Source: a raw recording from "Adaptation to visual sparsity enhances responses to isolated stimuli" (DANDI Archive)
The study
The authors image genetically targeted neurons of the motion-vision pathways in the optic lobe of living, head-fixed female flies (2-7 days old) by two-photon microscopy during light and dark patterns. They ask how responses depend on whether contrast changes are rare and isolated or dense.

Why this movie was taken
It is one of several recordings of Mi1, medulla cells of the ON (brightening) pathway, here expressing the voltage sensor ArcLight (R19F01 driver; slightly dimmer means depolarised). Top: fluorescence in one plane, background subtracted. Bottom: difference from each pixel's clip median (grey none, white brighter, black dimmer; ±90.9 raw units), more heavily smoothed. The clip is the first minute of 15 min, 0 to 59.62 s, 156 frames, each averaging 5 raw frames at a stated 13 frames/s (the file also carries a conflicting rate of 3), so fast signals are blurred. Stimulus identity and times, and scale, are not recorded. Speckle is photon noise; paired black and white edges may be tissue motion; faint stripes may be stray stimulus light. Motion and bleaching were not corrected for this clip. It was not chosen for its content and may be uneventful.

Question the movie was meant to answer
Does Mi1 fluorescence change during visual stimulation, where and when, and can this be told from noise or movement?

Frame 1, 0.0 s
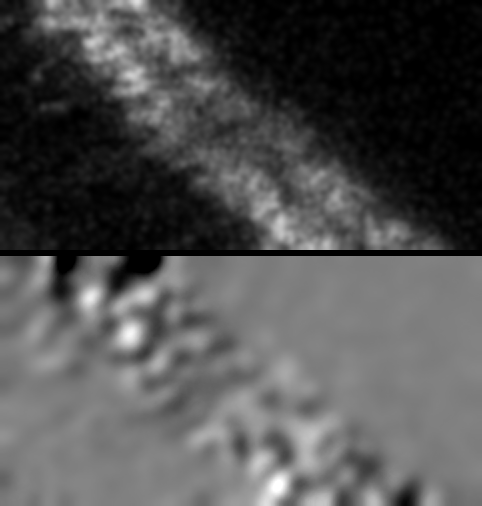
Mi1 neurons fill this band of medulla neuropil, their membranes carrying ArcLight, which dims as voltage rises. From other work, each medulla column holds one Mi1 cell, which branches mainly in layers M1, M5 and M9-M10. Lamina neuron L1 hyperpolarises when its column brightens and releases less glutamate; losing that inhibition, helped by parallel GABAergic pathways, lets Mi1 depolarise (PMC6845231). Mi1 then excites T4 cells, where ON motion direction is first computed. The experiment asks how such cells respond when contrast changes are sparse or dense, and a real response should appear as a small dimming, either in single columns or across the layer depending on the stimulus.

Here the arbors form two brighter strips along the edges of the band with a dimmer core, probably strata of processes within one layer group, though the plane's depth is not given. Individual columns cannot be separated. Relative to the clip median, the neuropil shows closely spaced bright and dark patches, strongest at its two brightest ends, while the unlabelled tissue beside it stays flat. Depolarisation could account for dark patches, but the adjoining bright ones suggest the brain sits slightly displaced from its usual position. One frame cannot establish a voltage response, so Mi1's activity state remains undetermined.

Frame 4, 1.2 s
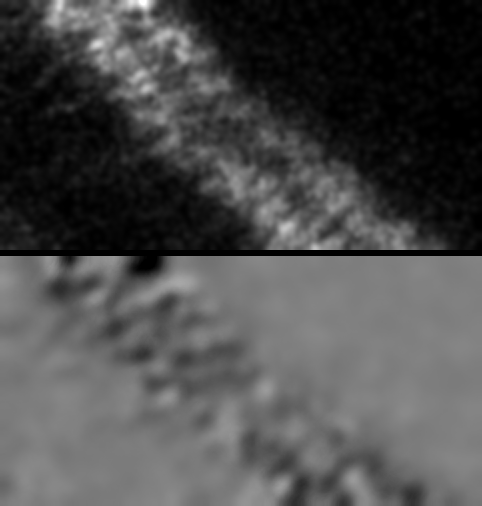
The brain is settling back toward its usual position, and this movement explains the patchy part of the change in Mi1 fluorescence. The same bright arbor clumps shift together along the band, and the paired bright and dark edges intensify at 0.4 s, then weaken by 1.2 s as the arbors come closer to their clip-median alignment. Depolarising Mi1 cells would dim in place, without bright partners beside them. In head-fixed flies, such displacements commonly come from muscle contractions or pulsation of the brain, though the cause here is unknown.

A second change is not a simple shift: once the displacement is allowed for, the arbors are 5 to 8% dimmer at 1.2 s than at 0.4 s, in both halves of the band. That is the direction expected if many columns depolarised together. However, the unlabelled tissue stays equally smooth, so nothing suggests that light from a display has arrived, and a small change in focal depth during the movement would dim all the arbors too. Focus is the simpler guess; dimming that recurs while the tissue is still would be better evidence of voltage.

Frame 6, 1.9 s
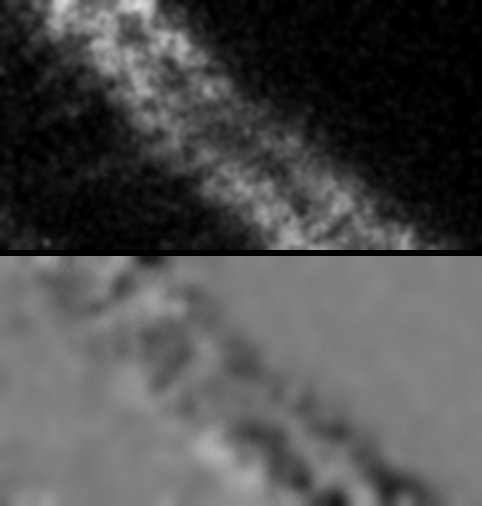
The Mi1 arbors have come almost back to their usual place along the band, but by 1.9 s they have slipped a little sideways, across their layers. In the half of the band farther from its brightest end, each of the two strata shows a brighter flank toward the faintly labelled neuropil and a dimmer flank on the opposite side. Voltage changes would have to be exactly opposed along both strata to mimic this, so a rigid shift is far more likely.

The dimming that might have been depolarisation is still common at 1.5 s, though its patches are rearranged, and by 1.9 s bright areas lie among the dark ones near the brightest end. With the shift allowed for, the arbors as a whole remain dimmer than at 0.4 s in both halves, so the loss of signal is real but not tied to particular columns. The unlabelled tissue is as smooth as before, with no sign of display light, so a change of focus as the brain moves fits better than a visual response, although it is not proven. The cause of the movement is unknown; muscle activity is one guess.

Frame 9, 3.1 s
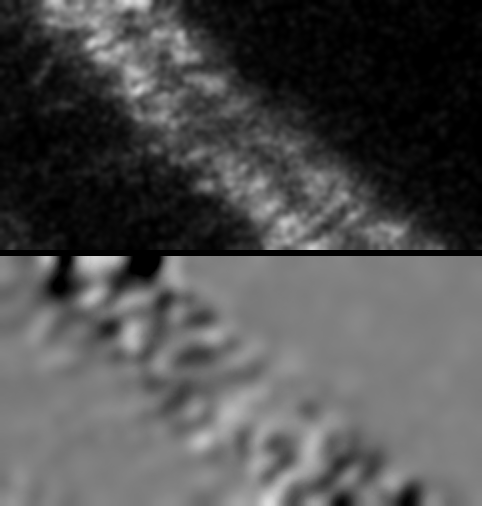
The Mi1 arbors have moved again, and this displacement, rather than a shared voltage change, dominates the signal. By 2.3 s the long paired flanks seen along both strata have broken into a fine mosaic of brighter and dimmer patches, and by 3.1 s recognisable arbor clumps lie slightly back along the band toward its brightest end. That end has darkened strongly in two places, with a bright patch between them, as expected when bright arbors slide off their usual position. The sideways shift at 1.9 s was therefore brief.

The whole mosaic weakens at 2.7 s and strengthens at 3.1 s, bright and dark patches together. Individual columns could respond with opposite signs to a patterned stimulus, but small movements or focus changes explain this more simply. The arbors also look crisper than at 1.9 s, perhaps because they moved less during each averaged frame. No layer-wide depolarisation stands out, while single-column responses remain unresolvable.

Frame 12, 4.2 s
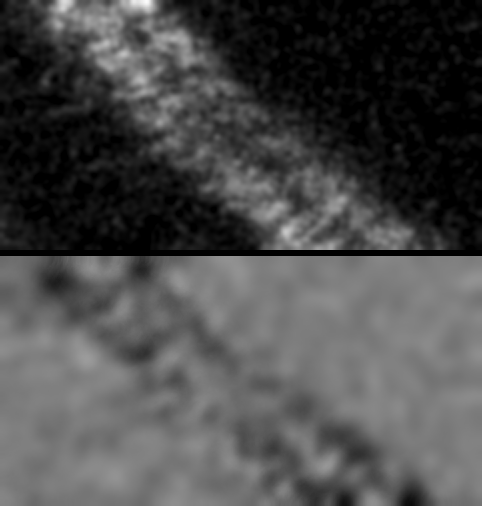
Mi1 neurons may be giving their first response to light. From 3.1 to 3.8 s the arbors stayed displaced toward the brightest end, with the paired dark and bright patches there holding their places. At 4.2 s the arbors move much closer to their usual alignment and the pairs fade, but the band does not simply return to its median. It becomes dimmer along its length, near the brightest end and at the opposite end, on both flanks. With the movement allowed for, ArcLight has dropped by about 5% within one frame, the direction of depolarisation.

In this same frame the unlabelled tissue first turns mottled. Noise alone would not lower the average brightness of the arbors, and the unlabelled tissue shows no matching fall. The mottling is probably stray light from the display, so a stimulus may have just begun. In two other flies recorded in the same way, the background also becomes noisier and the Mi1 neuropil dims at this moment, as expected of a shared stimulus programme. A focus change during the movement, or an effect of stray light on the detector, remains possible after one such frame.

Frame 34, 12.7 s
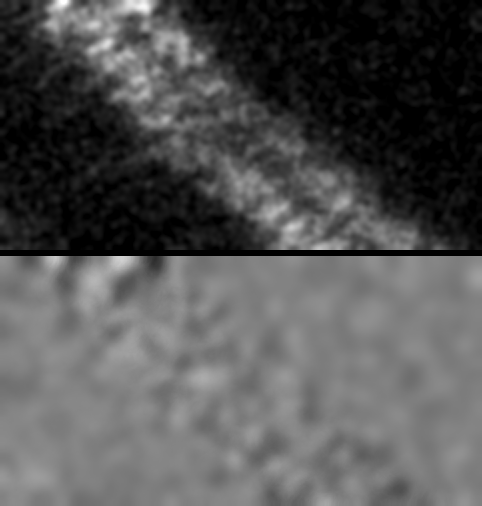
Mi1 fluorescence begins to follow a regular rhythm in this interval, probably that of the display. The unlabelled tissue is mottled from 4.2 to 6.2 s, smooth from 6.5 to 7.7 s, mottled from 8.1 to 10.0 s, smooth from 10.4 to 11.9 s, and mottled again from 12.3 s. The first cycle is unclear in the arbors, which recover within a frame of the dip at 4.2 s and do not brighten further when the tissue turns smooth. The second is clearer: ArcLight dims at 8.5 s, partly recovers, then rises about 5% along the whole band at 10.4 s, exactly as the mottling ends. It falls about 7% at 12.3 s as mottling returns, and has partly recovered at 12.7 s.

If mottling marks a lit display, Mi1 is more depolarised in light, most of all just after it comes on, as an ON cell should be. An effect of stray light on the detector would keep the same timing, though it should not relax while the mottling persists. Movement overlies this: from about 7.3 to 9.2 s the arbors are displaced away from the brightest end, and strong paired edges cross them.

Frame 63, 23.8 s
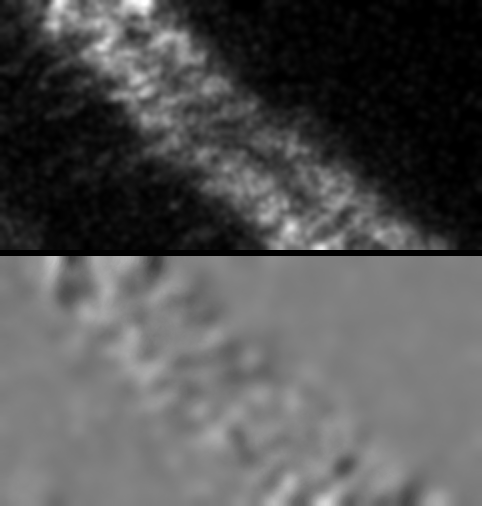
Mi1 neurons keep alternating between a more depolarised and a more hyperpolarised state, in step with what is probably a display turning on and off. The unlabelled tissue is mottled until 13.8 s, from 16.2 to 18.1 s and from 20.4 to 22.3 s, and ArcLight averages about 4 to 5% dimmer then than in the smooth phases between, from 14.6 to 15.8, 18.5 to 20.0 and 22.7 to 23.8 s. If light causes the mottling, Mi1 depolarises in light, as expected when L1's glutamatergic inhibition and parallel GABAergic inhibition are lifted.

The dim phase is not flat. The arbors are darkest in the first or second mottled frame, at 16.5 and 20.4 s, recover partly, and sag again by 18.1 and 21.9 s. The mottling stays about equally strong meanwhile, so stray light acting steadily on the detector would not produce this shape, whereas a strong onset response followed by a weaker, changing one could.

Movement continues on a smaller scale: at 20.0 s a dark streak crosses the neuropil, and by 23.8 s paired edges return at both ends. The two strata keep their arrangement, and single-column responses remain unresolved.

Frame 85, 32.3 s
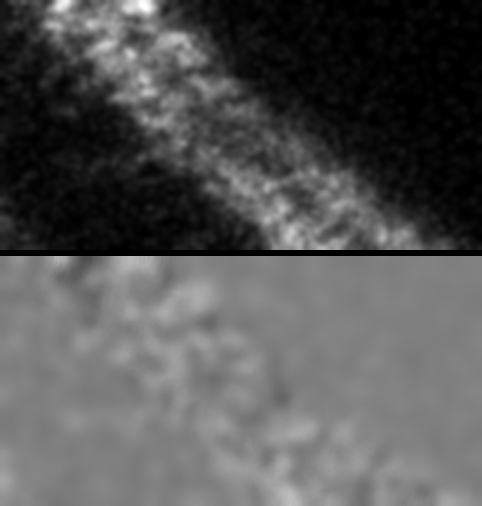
Mi1 neurons go through two more probable light responses, about 4 s apart. The first begins as the unlabelled tissue turns mottled at 24.2 s: at 24.6 s the whole band dims by about 10%, the deepest onset response since the brain settled, then recovers partly before dimming again at 26.2 s. ArcLight is bright along the band from 26.9 to 28.1 s, while the tissue is smooth. The second dim phase runs with the mottling from 28.5 to 30.4 s and averages about 5%. Brightness is back at 30.8 s and lasts to 32.3 s.

The surrounding tissue shows no comparable overall shift, so a uniform background offset explains this poorly, and the partial recovery inside each dim phase, under steady mottling, argues against a simple loss of detector gain. The onsets have kept a spacing of about 4.1 s since the mottling began, with roughly 2 s in each state. A full-field display alternating light and dark would do this, releasing Mi1 from inhibition in light and restoring it in darkness, though the stimulus itself is not recorded. Small displacements at 29.2 and 31.9 s overlie the signal, and single columns remain unresolved.

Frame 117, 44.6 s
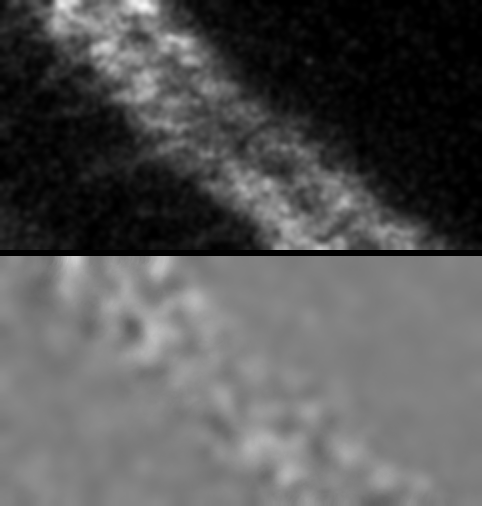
Mi1 neurons complete three more swings, with ArcLight dim while the unlabelled tissue is mottled, at 32.7-34.6, 36.5-38.5 and 40.8-42.7 s, and bright along the band while it is smooth, at 35.0-36.2, 38.8-40.4 and 43.1-44.6 s. The dim phases average about 4, 4 and 5% below their neighbours, so the response shows no fading over these cycles. The roughly 4.1 s beat holds, as expected of a periodic display driving Mi1 and not of random focus drift.

Mi1 is not steadily depolarised within each phase. At 40.4 s the band is bright; at 40.8 s it dims within one frame as mottling starts; by 41.2 s it is close to the bright level again, and it then sags until 42.3 s. The mottling changes little over that time, so the shape probably reflects a transient response to light onset followed by a slower, partial one, and not the stray light itself. Which inputs shape it cannot be told here.

The dark patches change places from frame to frame, so movement and photon noise still hide individual columns. The two strata keep their arrangement.

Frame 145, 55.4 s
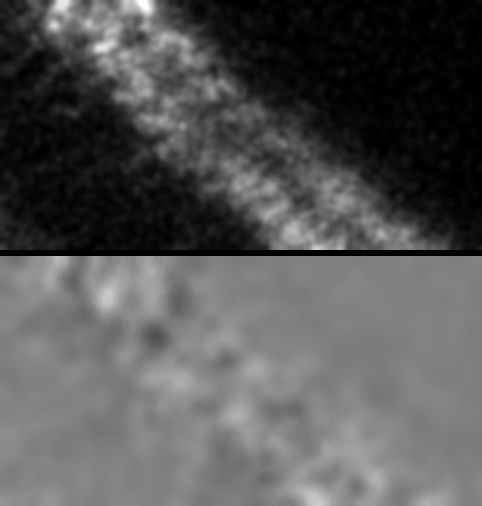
Mi1 neurons go through three further dim phases on the same beat, from 45.0 to 46.9, 48.8 to 50.8 and 53.1 to 55.0 s, each while the unlabelled tissue is mottled. They average about 4, 6 and 5% below the bright phases around them. The middle one is the strongest: ArcLight falls about 10% along the band at 49.2 s, recovers by half or more, and falls again by about 9% at 50.8 s, just before the tissue turns smooth and the arbors brighten at 51.2 s. The probable light response is therefore as large as in earlier cycles, with no sign of habituation.

The onset at 53.1 s is also the deepest frame of its phase, with the dimming covering much of the band before it becomes patchier by 53.8 s. Movement did displace the arbors slightly at 52.7 s, but the deep onset remains when this is allowed for, and it has recurred in most cycles, so a stronger response just after light onset is the better reading. By 55.4 s the background is smooth and brightening returns along much of the band, with dark spots near the brightest end. The two strata are unchanged.

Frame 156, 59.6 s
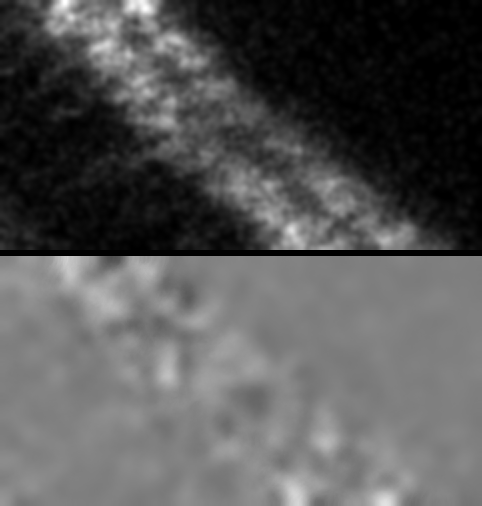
Mi1 neurons give a last probable light response on the expected beat, and it shows the two-part shape clearly. ArcLight is bright along the band from 55.4 to 56.5 s. Mottling begins at 56.9 s, and at 57.3 s the whole band dims by about 10%. By 57.7 s the arbors are back at their bright level although the tissue is just as mottled, and they then dim again to about 9% below it at 58.8 s. The mottling ends at 59.2 s, and brightness returns with it.

This rebound under steady stray light argues against a detector effect that simply follows the light. A strong onset depolarisation, a brief repolarisation and a slower second depolarisation would fit, although what the display showed within its lit phase is unknown. Small displacements at 56.9 and 58.1 s add paired edges near the brightest end, but the dimming remains when they are allowed for.

Over the minute, 14 onsets about 4.1 s apart make a shared, light-driven Mi1 response the most likely reading. Without recorded stimulus times it is not proven, and single-column responses remain hidden.

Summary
From other work, light hyperpolarises lamina neuron L1, which then releases less inhibitory glutamate; with parallel GABAergic pathways this lets Mi1 depolarise (PMC6845231) and excite T4 cells, where ON motion direction is first computed. ArcLight in Mi1 should dim with each depolarisation. Here the Mi1 arbors form two strata along a band of medulla neuropil and keep that arrangement throughout. In the first 4 s, brain movement dominates, giving paired bright and dark edges (0.0 and 3.1 s), and a displacement the other way along the band lasts from about 7 to 9 s. Movement is later much smaller.

From 4.2 s the unlabelled tissue alternates between noisy and smooth, about 2 s each, with 14 onsets 4.07 s apart; the noise is probably stray light from the display. Mi1 follows it. After 10 s, ArcLight averages about 4.6% dimmer in the noisy phases, suggesting depolarisation in light. On average it is about 8% below its bright level just after onset, recovers to about 3.5% within the next half second, and sags to about 6% before the light ends. It then brightens within a frame or two.

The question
Yes, probably. Mi1 fluorescence changes in step with the inferred stimulus, along the whole band and in both strata, most clearly at 24.6, 49.2, 57.3 and 58.8 s. The change keeps its size when movement is corrected, and it repeats in every cycle after the first, so noise or movement does not explain it. Frames at 0.0, 3.1 and 8.5 s show movement instead.

Voltage is the likeliest cause but is not proven. A subtraction error is unlikely, because the unlabelled tissue shows no matching fall and two other flies with roughly tenfold brighter signals dim on the same beat by 1 to 3%. A steady loss of detector gain would not give the recovery and second dimming seen while the noise stays constant. Stimulus times are missing, the first cycle is unclear, and single-column responses are not resolved.

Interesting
1. The response has two parts: a sharp onset dimming, a partial recovery, then a slower dimming. Two other ArcLight flies show a similar shape. Mi1 may depolarise briefly, be curbed by inhibition, then depolarise again, or the display may change within its lit phase. Confidence in the shape is good, in the cause low. Unaveraged frames, the stimulus record and blocking GABA receptors would test this.

2. The swing does not fade over the minute: the dimming is 4 to 6% in every full cycle after 10 s, with no downward trend. If it is voltage, Mi1 adapts little to this slow repetition. Both strata swing equally (about 4 to 5%), as expected if one cell's voltage spreads through both, but a multiplicative artefact would do the same. A voltage-insensitive fluorophore in Mi1 would separate these.

3. The largest brain displacements cluster in the first 10 s, averaging more than three times those later, and the arbors are then about 10% dimmer than afterwards. A focus shift as the brain settled is the simplest guess, since the two other ArcLight flies instead lose brightness over the minute. The fly may have been struggling, a state that could also change visual gain. Filming the legs and proboscis during imaging would test this.

